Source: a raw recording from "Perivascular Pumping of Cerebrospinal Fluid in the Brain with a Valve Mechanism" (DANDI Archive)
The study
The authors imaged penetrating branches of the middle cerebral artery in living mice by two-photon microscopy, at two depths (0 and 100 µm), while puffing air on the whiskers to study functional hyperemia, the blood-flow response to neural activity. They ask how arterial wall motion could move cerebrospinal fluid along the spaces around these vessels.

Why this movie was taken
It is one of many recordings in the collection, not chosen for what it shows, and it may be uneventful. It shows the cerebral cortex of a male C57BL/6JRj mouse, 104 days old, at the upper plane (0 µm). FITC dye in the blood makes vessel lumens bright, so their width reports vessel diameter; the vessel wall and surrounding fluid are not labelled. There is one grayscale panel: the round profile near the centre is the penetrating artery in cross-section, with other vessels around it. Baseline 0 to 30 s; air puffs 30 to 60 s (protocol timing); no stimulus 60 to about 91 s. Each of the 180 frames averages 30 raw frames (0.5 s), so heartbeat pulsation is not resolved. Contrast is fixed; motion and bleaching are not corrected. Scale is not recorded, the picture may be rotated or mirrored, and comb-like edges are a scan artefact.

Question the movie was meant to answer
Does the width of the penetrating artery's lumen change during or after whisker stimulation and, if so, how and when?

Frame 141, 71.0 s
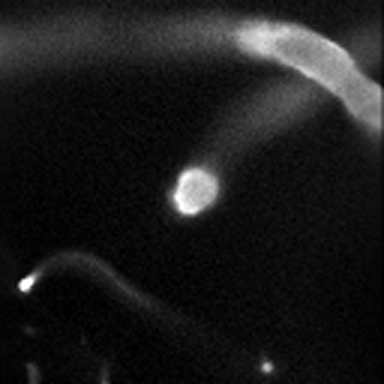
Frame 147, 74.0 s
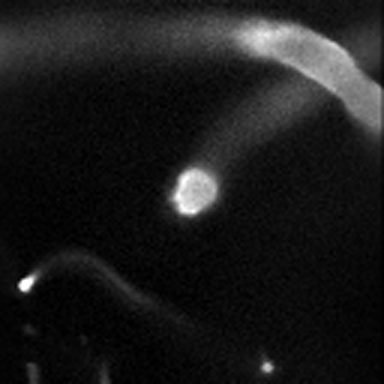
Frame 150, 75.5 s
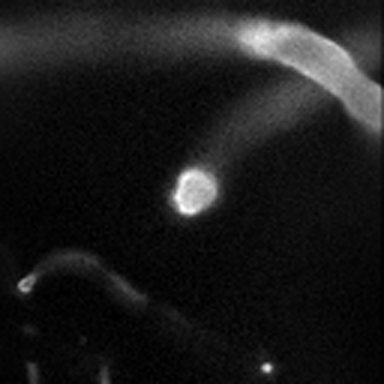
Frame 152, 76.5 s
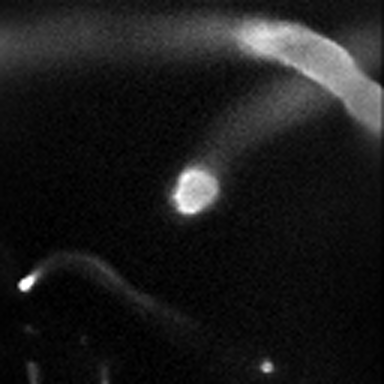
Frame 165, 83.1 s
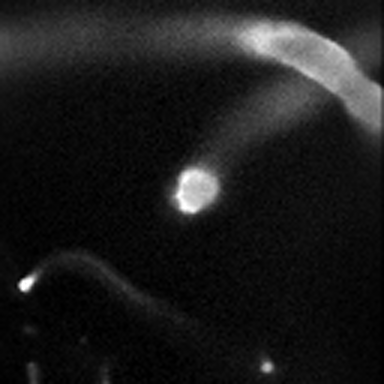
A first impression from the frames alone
A blood-cell queue appears to spread upstream along the small curved vessel. Seen: a dim core occupies the bright end at about 74.5 s and again at 75.5 to 76.0 s. A dark gap then breaks the middle stretch from 77 s (clear at 77.5 s), and the round vessel at the far end falls to about half its brightness over 77 to 80 s before recovering by 82.6 s. The gaps themselves creep toward the bright end. Crowding is thus seen first downstream and later upstream, while the cells move downstream. Inference: a large or slow cell, perhaps a leukocyte, paused at the exit and red cells queued behind it, like the tail of a traffic jam. Known: white cells are larger and stiffer than red cells and can hold up capillary flow. The artery's width is steady at this time, so local arterial tone need not be the cause.

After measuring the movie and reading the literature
Blood briefly stalls in one brain capillary
For about six seconds the blood in one small brain vessel slowed to a stop-and-go crawl, so that dark gaps (probably blood cells) became visible; the row moved nearly together, with no sign at this time resolution of a queue growing backwards along the vessel.

What could not be tested comes first. Raw frames, labels and scale were not available, so the cause of this event, the cell type, normal flow speed and any spread of slowing faster than 0.5 s are open. The claim covers one event in one capillary.

Blood in a capillary normally moves too fast for cells to survive half a second of averaging, so the lumen looks smooth. The curved vessel is smooth for 73 s, banded for about 6 s (frames 148-160), then smooth again. The banding is real: texture is 0.11-0.21 against a maximum of 0.072 elsewhere, with drift below half a pixel and stable brightness in the artery and pial vessel. Averaging hides fast cells and blurs moving ones, but it cannot create bands that slide along the vessel with irregular spacing.

The first reader's sightings are right: a dim core in the bright end, a gap in the middle, then a dimmer far vessel. The upstream ordering is not. Banding begins at frame 148 and ends at 160 in all three thirds of the vessel. Gaps are already parked upstream while the core sits in the bright end. Shifts in the three thirds agree within 5 px in 9 of 13 steps and within 7 px in 12 of 13. Simulated queues moving at 15-25 px per frame agreed within 5 px in only 7-23% of steps and darkened to 0.70-0.81, while the real vessel stayed at 0.97-1.03. A slow queue, 8 px per frame, would be poorly detected.

Some measurements go the other way. Step 149-150 differs by 13 px, the far gap moves 12 px while the others move 18-21 over frames 153-158, and the middle third dips to 0.88-0.91 for four frames. The train is therefore only nearly rigid.

The best reading is a brief, incomplete stall. That its origin lies outside the visible segment is inferred. Arterial diameter falls about 2% and does not rebound.

Stall-like episodes are clear in 2 of 5 other movies, ambiguous in 2 and absent in 1; a neighbouring capillary here has three, and this capillary has none in a later recording. Published two-photon work describes brief stalls, mostly under 8 s (PMC10495839), including in healthy mice (PMC12340613). The source record does not mention them; its paper could not be opened. The event is real, the jam is not supported, and the phenomenon is known.

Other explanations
(1) Queue growing upstream inside the visible segment (about 0.04). For: a dim core is in the bright end early, the far vessel dims later, and the mid third dips to 0.88-0.91 in frames 152-155. Against: simultaneous onset in 3 of 3 thirds, shift agreement, unchanged mean brightness; the control shows the test would find queues at 15-25 px/frame. A queue forming within 0.5 s, a very slow one, or one outside the segment is not excluded.
(2) A leukocyte as the cause (about 0.3, a sub-case of the stall; untested). For: a published cause of stalls; the core nearly fills the bright end. Against: no label or scale, and a bright rim remains.
(3) Flow diversion or pressure change at a junction without a plug (about 0.5, a sub-case; untested). For: the segment slows and restarts together. A bottom-edge vessel is 1.32x during the event, but it was bright from frame 133 and also at 88-115, so the link is weak.
(4) Motion, focus or scan aliasing (about 0.03). Against: other vessels are stable, gap spacing is irregular, the pattern translates along the axis. Frames 25-26 do dim uniformly, like a focus event, without gaps.
(5) Constriction of the penetrating artery (about 0.03). A 2% fall is present, but it does not recover when flow returns.

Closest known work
Nearest: PMC10495839 (opened, passages), Bessel-beam two-photon imaging of brief capillary stalls in mouse cortex. Same: cell shadows held along a capillary for seconds, vessel space-time plots, most events under 8 s; 13.0% of capillaries stall in 10 min at 4-8 months. Different: they require stationary shadows in consecutive 1.75 s frames; here cells creep between pauses. Left as new: only the finer-timed stop-and-go movement of one event, which is a detail of a known phenomenon.
PMC12340613 (opened, passages): brief stalls, also in healthy mice, lower capillary oxygen. Same: brief stalls with recovery. Different: oxygen and flux, not cell movement.
PMC8962364 (abstract only): stalling through leukocyte-endothelial interaction after pericyte loss; a possible cause, untested here.
PMC11710454 (abstract only): neutrophils obstruct capillaries in an Alzheimer's model; cause identified there, not here.

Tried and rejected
Tested and rejected as causes: in-plane drift, focus or bleaching from other vessels, duplicated frames, arterial constriction. Upstream propagation was tested by segment shifts, by onset per third and against simulated queues; net accumulation by mean brightness. The texture detector finds episodes visible by eye in other vessels. Not possible: raw-frame timing, cell identity, normal flow speed, reading the source paper.

